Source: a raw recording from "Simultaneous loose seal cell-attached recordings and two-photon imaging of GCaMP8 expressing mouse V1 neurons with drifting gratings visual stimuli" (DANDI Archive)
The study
The authors test how quickly and sensitively green calcium sensors (jGCaMP8s, 8m, 8f, jGCaMP7f, XCaMP-Gf) report action potentials in layer 2/3 of mouse primary visual cortex, combining two-photon imaging with a loose-seal pipette recording of one neuron.

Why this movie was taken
It is one recording of many, not chosen for its content. A lightly anaesthetised male mouse expresses jGCaMP8s (AAV, synapsin promoter), which brightens as calcium rises, in cell bodies and neuropil. Top: fluorescence, fixed contrast. Bottom: same field, dF/F against each pixel's 25th percentile, black -12.8% to white +153.8%. The recorded pyramidal neuron is about 43% from left, 74% from top of each panel. Depth 68 µm; 0.39 µm pixels; 0 to 59.52 s, 243 frames about 0.25 s apart, each averaging 30 raw frames (122 Hz), so single-spike timing is blurred. Motion-corrected by the authors, smoothed; bleaching uncorrected. Full-field gratings (1 Hz, eight possible directions) last 2 s, starting at 1.7 s and every 4 s after. Pipette spikes (approximate, s): 19.9-20.0, 28.4-28.5, 40.3, 47.9-48.2, 48.8, 49.2, 49.8, 52.1-52.4, 52.9, 56.2, 56.6, 57.1-57.2.

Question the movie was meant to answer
How does fluorescence in the recorded neuron relate to its spikes, and what do other cells and neuropil do during and between gratings?

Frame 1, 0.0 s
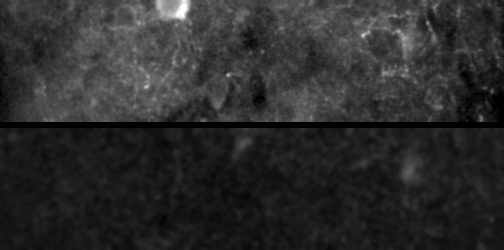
This is the upper part of layer 2/3 in mouse visual cortex, where pyramidal cells and interneurons sit in neuropil, a dense mesh of dendrites, axons and synapses. Spikes open voltage-gated calcium channels. Calcium then binds the calmodulin part of jGCaMP8s, which brightens, and fluorescence falls as pumps and buffers clear the calcium. In dendrites, synaptic input through NMDA receptors can add calcium without a somatic spike, so neuropil signal mixes many sources. Gratings should drive neurons tuned to their direction, while the loose-seal pipette reports one cell's actual spikes.

At this moment the screen shows no grating, and the cortex is mostly quiet. The recorded pyramidal neuron shows as a dim, tapering soma with no dF/F rise, which fits its silence until 19.9 s. Two local patches stand slightly above baseline: an elongated one up and to the right of the recorded cell, probably a dendrite or small group of processes, and one beside the dark round cell body outlined by bright processes. They suggest ongoing spontaneous activity, or decay from events before the recording. The very bright soma at the field edge shows almost no dF/F, so its brightness probably reflects heavy sensor expression or steadily high calcium rather than a transient now.

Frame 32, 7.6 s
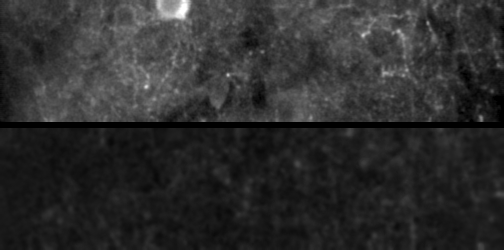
Visual input now shows as a weak calcium rise spread through the neuropil, while strong local events stay sparse. Diffuse signal climbs by roughly 5-9 percentage points of dF/F within about half a second of each of the first two gratings, faintest to the eye but shared by most of the field; many weakly driven dendrites and axons probably add up to it.

The patch beside the dark, process-outlined cell body fades almost completely by 1.2 s, so its larger return, strongest near 2.7 s during the first grating (45°), is a new calcium entry. It is still raised at 3.9 s, just after that grating ends, and gone by 5.2 s; it barely responds during the second grating (315°). Direction tuning could explain this, but the patch was also active before any grating, so spontaneous activity is equally possible. Its diffuse shape suggests dendrites or a cell slightly out of focus.

Other processes light up without a stimulus: a short oblique one at 1.2 s, and a vertical one near the left edge at 5.2 s, probably a dendrite. The recorded neuron shows no clear rise through both gratings, matching its lack of spikes. Either the gratings did not suit it or its input stayed below threshold.

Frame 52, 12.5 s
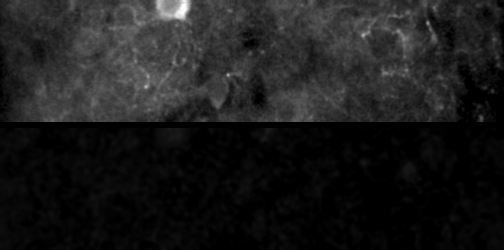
Several processes take up calcium together just before the third grating (0°, 9.7-11.7 s). From 9.1 s, with no grating shown, calcium rises along a straight oblique process up and to the right of the recorded cell, and more weakly in a shorter process between it and the recorded cell. By 9.6 s the shorter one is the brighter, and further thin processes and a patch nearby have joined. The two run at different angles and peak at different times, so they are probably separate dendrites or axons recruited by shared spontaneous input; both have faded by 10.1 s. The vertical process near the left edge is also raised again, so it is active repeatedly without a stimulus.

Diffuse neuropil signal is raised early in the grating, then falls from 10.1 s while it continues and drops below its earlier level by 12.5 s. The fine structure stays the same and the very bright soma hardly changes, so falling neuropil calcium explains this better than a focus shift.

The patch beside the dark, process-outlined cell body rises faintly at 10.1 s, peaks at 11.8 s, just after the grating ends, and is weaker by 12.5 s. Its oval core with thin extensions suggests a slightly out-of-focus soma or thick dendrite; visual drive remains unproven. The recorded neuron stays flat, matching its silence.

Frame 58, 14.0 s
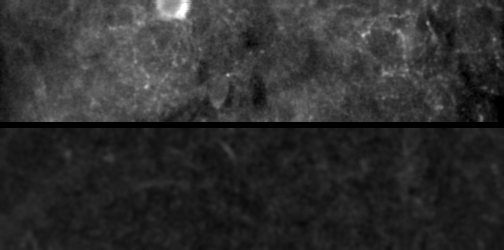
Several processes take up calcium together while the screen shows no grating, so this burst is probably spontaneous. The oblique process up and to the right of the recorded cell brightens by 12.8 s, is strongest at 13.0-13.3 s, and has almost faded by 13.5 s. Its signal now extends well beyond the stretch that lit at 9.3 s, as one thin line running obliquely toward the lower field edge, which suggests one dendrite, perhaps invaded by a brief spike or burst. The shorter process that lit with it at 9.3 s stays silent, so it probably belongs to another cell. The farther, fainter part disappears first, probably because its smaller signal reaches background sooner. The vertical process near the left edge and a faint strand near the upper field edge also rise at 13.0-13.3 s, suggesting shared input, though chance overlap is possible.

By 14.0 s, 0.3 s into the fourth grating, dF/F has risen by about 11 percentage points across the field and a short separate oblique process lights up. This is probably early visual drive of neuropil: fine structure is unchanged and the very bright soma rises far less. The recorded neuron remains without a distinct transient, matching its silence.

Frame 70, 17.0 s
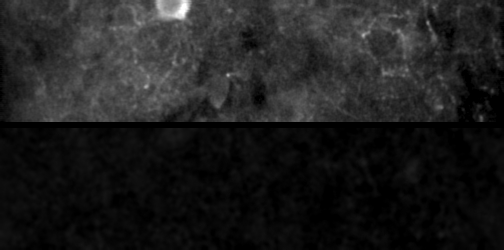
The fourth grating (270°, 13.7-15.7 s) coincides with the strongest activity so far. The oval patch beside the dark, process-outlined cell body takes up calcium by 15.0 s, stays high through 15.5-16.0 s, then fades quickly. A thin process now extends from its upper end, favouring a slightly out-of-focus soma with its dendrite. It has risen around three of four gratings, so visual drive looks more likely. Near the right edge another probable cell, with a bright tip and a dimmer body, jumps at 14.3 s, about half a second after onset, and fades from 14.8 s.

Near the upper edge, two oppositely slanted processes alternate: one is bright at 14.0, 14.8-15.0 and 15.7-16.0 s, the other at 14.3-14.5 and 15.2-15.5 s. This fits processes following opposite phases of the 1 Hz grating, though so few cycles cannot prove it.

Diffuse signal rises by about 16 percentage points during the grating and drops by 16.5-17.0 s. Dark, unlabelled gaps gain less than half as much light as the neuropil, so stray screen light explains little, and rising and falling neuropil calcium is the better reading. The recorded neuron, silent, shows no distinct transient.

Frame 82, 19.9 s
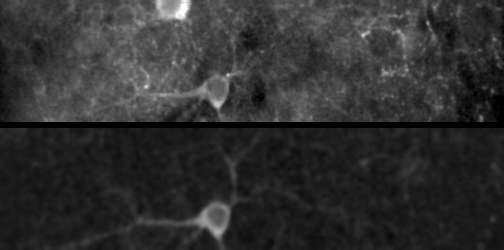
The recorded pyramidal neuron has fired, and calcium has risen through its soma and dendrites together. It shows no transient at 19.4 s, yet by 19.9 s, when the pipette reports about six spikes, the soma rim, the long lateral dendrite and a forked upper dendrite all stand out. Spikes probably back-propagated from near the soma and opened calcium channels along the way. Thinner branches are fainter, from weaker calcium entry or mixing with background. The dim centre is the nucleus, up by about 43% against 70% in the rim; at rest it is nearly as bright as the rim, so the difference probably reflects calcium that has not yet reached it.

The fifth grating (0°) ended at 19.7 s, so this could be an off-response, late drive or a spontaneous burst. The oval patch rises only faintly during this grating, consistent with direction tuning.

Diffuse signal stays low at 18.0 s, rises by 18.4 s and outlasts the grating, making stray screen light less likely. The very bright soma hardly changes meanwhile, so a focus shift is not needed to explain it.

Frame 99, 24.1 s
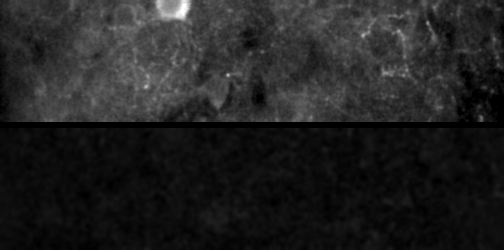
The recorded neuron is clearing the calcium from its spikes, and no new spikes interrupt the decay. Its thin dendrites clear first: by 20.7 s the forked upper dendrite is gone and only the proximal lateral dendrite remains faint, whereas the soma is still bright. Thin processes have more membrane per volume, so pumps and exchangers probably empty them faster. The soma fades steeply by 21.4 s, is a trace at 22.6 s and is near background afterwards. Sensor unbinding also slows this decay.

The nucleus draws level with the rim by 20.4 s and then stays the brighter of the two, by about a third in dF/F, as both fade. Calcium therefore probably diffused in through nuclear pores and leaves the nucleus more slowly. In cultured hippocampal neurons calcium crosses the nuclear envelope without measurable delay (PMC1950097), so the lag may mostly reflect diffusion distance from the cell membrane and sensor kinetics.

The sixth grating (315°, 21.7-23.7 s) evokes no new transient here or clear rise in the oval patch. Diffuse signal again rises by 22.1 s and is low by 24.1 s, supporting visually driven neuropil. A short oblique process lights at 21.9-22.1 s.

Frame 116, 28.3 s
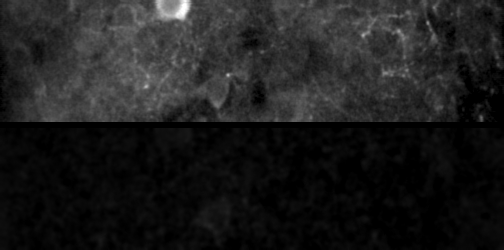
The recorded neuron stays quiet through the seventh grating (135°, 25.7-27.7 s), while processes around it take turns admitting calcium. Before onset, at 24.8 and 25.6 s, the vertical process near the left edge brightens together with two oblique processes that slope down on either side, above the recorded cell. Shared spontaneous input could recruit them together. Small puncta also light at 25.6 s; they may be boutons, spines or processes crossing the focal plane.

During the grating the active set changes: a process at the upper right edge is bright at 26.1-26.3 s and again at 27.1 s, and another, up and left of the recorded soma, emerges by 26.8-27.5 s. The oval patch stays unresponsive.

Diffuse signal is already raised at 25.6 s, so visual drive alone may not explain it, though frame averaging blurs onset. It falls to a trough by 28.3 s. There the recorded soma has edged up while the neuropil and the very bright soma have not, so the spikes at 28.4-28.5 s are probably just beginning to load it.

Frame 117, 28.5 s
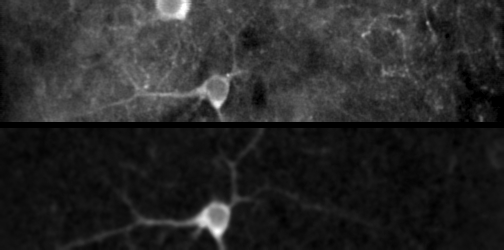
The recorded pyramidal neuron has fired again, and within one frame calcium has risen through its soma and all its visible dendrites, matching the pipette spikes at 28.4-28.5 s. The same lateral and forked upper dendrites as at 19.9 s light up, along with a thin branch running right and a process leaving the soma's tapered pole. This repeat fits back-propagating spikes entering the whole tree, though 0.25 s frames cannot show the direction of spread. Thin distal branches again show a smaller rise, probably because background dilutes them.

The nucleus lags the bright rim, as before (about 68% against 105%); its partial signal may be early calcium entry plus light from cytoplasm above and below.

No other cell body in the field shows a matching transient, although diffuse neuropil signal lifts from its trough in the same frame, so shared input may have arrived with the burst. The spikes come about 0.7 s after the seventh grating, later than the first event followed the fifth, which favours spontaneous firing over a fixed off-response. The faint soma at 28.3 s now looks like its onset.

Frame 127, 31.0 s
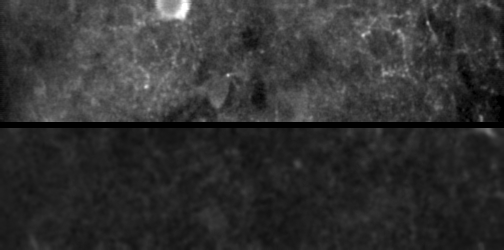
The recorded neuron is pumping out its calcium load, and the smooth decay matches the pipette's silence. As after the first event, thin branches recover first: by 29.0 s the forked upper dendrite is barely visible and only the proximal lateral dendrite stays faintly raised, while the soma takes until about 31.0 s to become a trace. This repeat supports geometry-dependent clearance, with sensor unbinding adding to the tail. The nucleus already matches the rim by 29.0 s and then stays slightly brighter, so calcium probably equilibrates across the nuclear envelope within about half a second and leaves the nucleus more slowly.

The eighth grating (135°), on from 29.7 s, adds no detectable new calcium to this neuron or the oval patch. Diffuse signal had already climbed by 28.8-29.3 s, before onset and just after the recorded neuron's burst, dips slightly at 29.8 s and is similar at 30.3-31.0 s. Spontaneous network input therefore probably raised it, and the grating at most sustains it. Separate processes still take turns: the vertical one near the left edge at 29.3-29.8 s, an oblique one up and left of the soma through 30.5 s, and one at the upper right corner by 31.0 s. The first two are active across grating onset, so the grating need not have triggered them.

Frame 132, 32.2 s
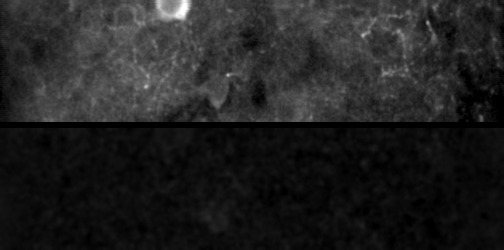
The neuropil is falling back to a low-calcium state after the eighth grating ends at about 31.7 s. Diffuse signal holds through 31.7 s, slips by 32.0 s and drops clearly across the field by 32.2 s. Stray screen light should stop at once, so the lag better fits weakening synaptic drive plus calcium clearance and sensor unbinding, although a focus shift could add to the final step.

Late in the grating, single processes still admit calcium briefly. The one at the upper right corner has nearly gone by 31.5 s, faint oblique strands above and left of the recorded soma appear at 31.5-31.7 s, and a straight process at the lower right corner lights only at 31.7 s. These are probably separate dendrites or axons.

The recorded neuron, silent, gains no new transient. Its soma still stands out faintly at 32.2 s, either from a residual tail or because the surrounding neuropil has dropped more. The oval patch stays unresponsive.

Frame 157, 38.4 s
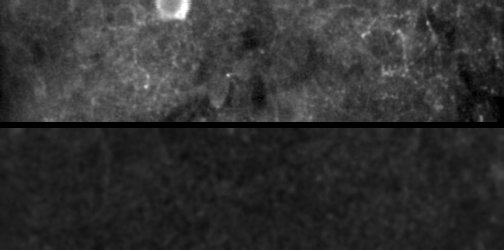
The recorded neuron has returned to rest. Its faint somatic signal at 32.2 s has merged with background by 33.2 s, and no distinct transient follows, matching its silence through the ninth grating (315°, 33.7-35.7 s). The oval patch also stays unresponsive.

The surrounding neuropil keeps fluctuating, but not simply with the stimulus. Diffuse signal is already raised at 33.2 s, before the grating, is no higher on average during it, rises again with no grating near 36.7 s, and reaches a trough at 37.4 s. It then rises across the field by 38.4 s, 0.7 s into the tenth grating (0°). Some gratings therefore fail to lift it and spontaneous network activity probably contributes.

Single processes still act separately: a long, straight oblique one left of the recorded soma, probably a dendrite or axon, lights only at 33.2 s, and a short one farther up and left at 34.2 s, early in the grating. At 38.4 s the vertical process near the left edge is faintly active again, and a body cut by the right field edge has begun to take up calcium.

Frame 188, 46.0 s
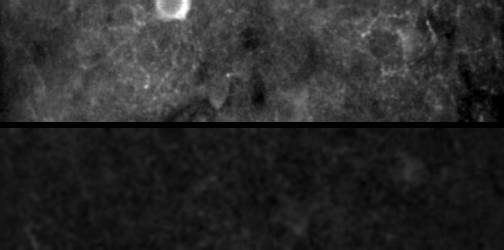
The recorded neuron has fired once more, and other cells nearby fired strongly around it. The three spikes at 40.3 s lift its soma rim by about 50%, roughly half the peak of the earlier six-spike bouts, with the nucleus again lagging; by 40.8 s the nucleus matches the rim, and by 42.3 s both have merged with background. All three of this neuron's events so far began within about 0.7 s after a grating ended, two of them 0° gratings, so a variable off-response is more plausible, though most offsets evoke nothing.

A body at the right edge brightens during the tenth grating, peaking at 38.9 s and fading by 40 s. Another at the lower field edge jumps at 44.0 s, 0.3 s after the eleventh grating (225°, 41.7-43.7 s), and is almost clear by 45.3 s; both are probably neurons that fired.

The oval patch, nearly silent since the fourth grating, responds to the eleventh. By 42.3 s it glows with a long process above and below; by 43.5 s the body is brighter but the process weaker, and it leaves only a trace by 46.0 s. This supports a slightly out-of-focus, direction-tuned soma with faster-clearing dendrites. Diffuse signal rises and falls with this grating, supporting visual drive. At 44.8 s, with no grating, the oblique process up and right of the recorded cell reactivates.

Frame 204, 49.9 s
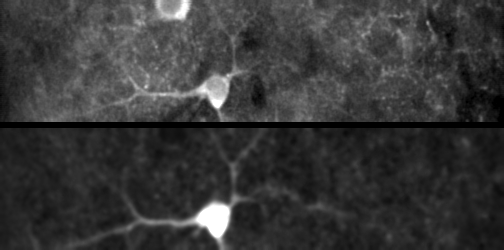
The recorded neuron has entered its most active spell so far, and calcium from successive spikes is accumulating in its soma. The first transient, at 48.0 s, coincides with the 47.9-48.2 s spikes and repeats the bright rim, lagging nucleus and filled dendritic tree. By 48.7 s the thin branches have mostly cleared while the soma, nucleus included, remains loaded. Spikes at 48.8 and 49.2 s refill the dendrites, and after the 49.8 s spiking the soma exceeds the dF/F display ceiling. Residual calcium and the sensor's cooperative binding probably enlarge this last step, so brightness does not simply count spikes.

A fourth onset soon after a grating ends (47.7 s) strengthens the off-response idea, but the later spikes suggest sustained depolarisation too. Other cells join in. At 47.0 s, during the twelfth grating (180°), a ring-shaped soma toward the upper left, a body near the lower edge to the right of the recorded cell, and the oval patch are active together, suggesting visual drive of a small group. At 48.9 s, between gratings, a soma near the lower right lights with its own dendrites just as the recorded cell fires its second burst, so the two probably shared an input.

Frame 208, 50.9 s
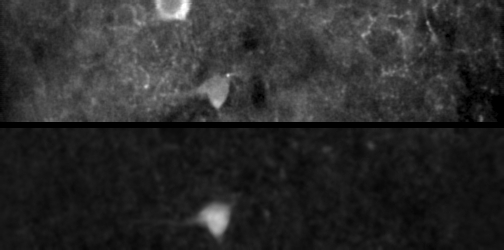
The recorded neuron is clearing its largest calcium load so far, and the unbroken decay matches the pipette's silence after 49.8 s. Its dendrites again empty first: the forked upper and right-hand branches are faint by 50.2 s and almost gone by 50.4 s, and the lateral dendrite is only a trace by 50.9 s. The soma stays near or above the dF/F display ceiling through 50.4 s and is still well raised at 50.9 s, probably because its larger load takes longer to remove and calcium unbinds slowly from the sensor. In the fluorescence panel the rim slightly outshines the nucleus at 49.9 s; from 50.2 s the nucleus is the brighter, and it stays so, fitting calcium that enters the nucleus late and leaves it slowly.

The thirteenth grating (0°) began at 49.7 s, so the 49.8 s spiking falls just inside it, probably too early for a cortical visual response to be certain. No further transient follows, so the grating may not suit this cell or may even suppress it. Diffuse signal peaks near 50.2 s and falls by 50.7-50.9 s while the grating continues, weakening the case for consistent visual drive.

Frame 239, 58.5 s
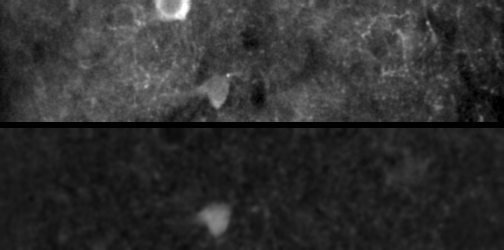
The recorded neuron fired two more bouts, and their calcium again built up. At 52.1 s its lateral dendrite lengthens in dF/F while the soma is still emptying, probably the first calcium from the 52.1-52.4 s spikes; the soma is fullest at 52.4-52.6 s. The single spike at 52.9 s leaves no step on the decay, which runs through the fourteenth grating (45°, 53.7-55.7 s) to a trace at 56.1 s. Spiking from 56.2 to 57.2 s refills soma and dendrites, past the display ceiling at 57.3 s, with the nucleus lagging the rim at first. At 58.5 s the dendrites have cleared and the soma, nucleus now slightly ahead, is still draining.

A smaller cell beside the lateral dendrite joins the first bout: at 52.4 s its tip and round body jump by about 60%, then fade over a second. It rises weakly again at 56.3 s. Two neighbours firing together suggest shared excitatory input.

Three gratings in a row (ending 47.7, 51.7 and 55.7 s) are now followed within about 0.5 s by firing. This favours an off-response or release from suppression, though slow spontaneous depolarisations remain possible.

The oval patch responds again to the 45° grating, near 54.8 s. Diffuse signal, lowest near 53.6 s, is higher during this grating, fitting partial visual drive.

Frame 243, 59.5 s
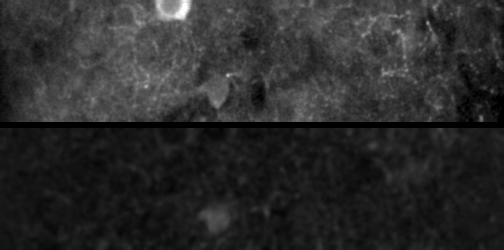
The recorded neuron spends the end of the movie clearing calcium from the 56.2-57.2 s spikes, and its silence lets the decay run unbroken. Somatic signal falls steadily from 58.5 s but is still about a third above baseline at 59.5 s, with the nucleus slightly higher than the rim. The fifteenth grating (225°, 57.7-59.7 s) is on throughout and adds no visible transient, though a small one could hide in the decay.

A small spot beside the dark cell body next to this neuron is slightly stronger from 58.8 s, and a thin, branching strand continues from it by 59.3-59.5 s. The spot was already raised during the fourteenth grating. It lies where a short hooked branch lit during some of the recorded cell's bouts, but it does not fade with that cell's dendrites, so it could be a crossing process of another neuron or calcium held locally in the branch. Near the oval patch only a weak, diffuse rise appears, much smaller than its response to the earlier 225° grating, so its visual response varies from trial to trial.

Overall, each spike bout raised this neuron's calcium. Six of fourteen grating offsets preceded firing within about 0.7 s, suggesting an inconsistent off-response; the last offset falls after the movie.

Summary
Layer 2/3 neurons convert spikes into calcium: depolarisation opens calcium channels, jGCaMP8s brightens as it binds calcium, and clearance and unbinding dim it again. The recorded pyramidal neuron was silent with no distinct transient until 19.9 s, when calcium rose within a frame or two through its soma and dendrites. It fired again at 28.4 and 40.3 s, then in longer bouts at 47.9-49.8, 52.1-52.9 and 56.2-57.2 s, when calcium accumulated and the soma exceeded the display ceiling. Thin dendrites lost half their signal in about 0.25-0.5 s, the soma in about 0.5 s after small bouts and nearly 1 s after large ones; it was still raised at 59.5 s. Other cells fired briefly: near the right edge at 14.3 and 38.9 s, at the lower edge at 44.0 s, three together at 47.0 s, and one each beside the recorded cell's bursts at 48.9 and 52.4 s. An oval patch, probably a slightly out-of-focus soma, responded to only some gratings. Diffuse neuropil signal rose with most gratings, by about 5 percentage points on average and up to 17, with spontaneous fluctuations of similar size.

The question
The movie answers this partly. The link between spikes and fluorescence is clear: every pipette bout raises somatic calcium (19.9, 28.5, 40.3, 48.0, 49.9, 52.4 and 57.3 s), and no distinct transient appears without spikes. From rest, three spikes (40.3 s) lifted the soma rim by about 50% and six spikes by 105-126%, so the response is graded. Closely spaced spikes sum, and a lone spike at 52.9 s left no step on the decay, so brightness does not give spike counts here. During gratings, neuropil typically rose within half a second and fell around offset. Fine structure stayed the same and dark gaps gained far less light, so focus shift or stray screen light explains little; two other recordings show the same rhythm. Yet some gratings added nothing (29.7, 33.7 s), and neuropil also rose without one (28.8, 36.7 s). Between gratings, single processes and whole cells still took up calcium (9.1-9.6, 13.0, 48.9 s).

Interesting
1. The recorded neuron began all six bouts 0.2-0.7 s after a grating ended and fired almost entirely between gratings. Three bouts followed 0° gratings, out of three such offsets after 11.7 s. A jGCaMP8s neuron from another mouse also fired mostly between gratings. This could be an off-response, release from inhibition or a network-wide depolarisation, since neighbours fired with it at 48.9 and 52.4 s. Confidence is moderate: eight other offsets evoked nothing. Vary grating duration, repeat each direction and record membrane potential.

2. The nucleus lags the cytoplasmic rim in the first frame of each bout from rest, matches it within about half a second, then stays brighter through the decay. Calcium may enter through nuclear pores, leave slowly and influence transcription. I am confident in the order but less so in the cause, because out-of-focus cytoplasm contributes light. Fast line scans with nucleus-targeted and cytoplasmic sensors would test it.

3. The oval cell responded to 225°, 180°, 270° and both 45° gratings but little or not at all to 0°, 135° and 315°, which suggests tuning around the 45°/225° axis. Confidence is low to moderate: the second 225° response was weak, and it was also active before any grating. Near the upper edge, two processes alternated about every half second at 14.0-16.0 s, as if following opposite phases of the 1 Hz grating. Analyse the 122 Hz data over many repeats and shift the grating's starting phase.

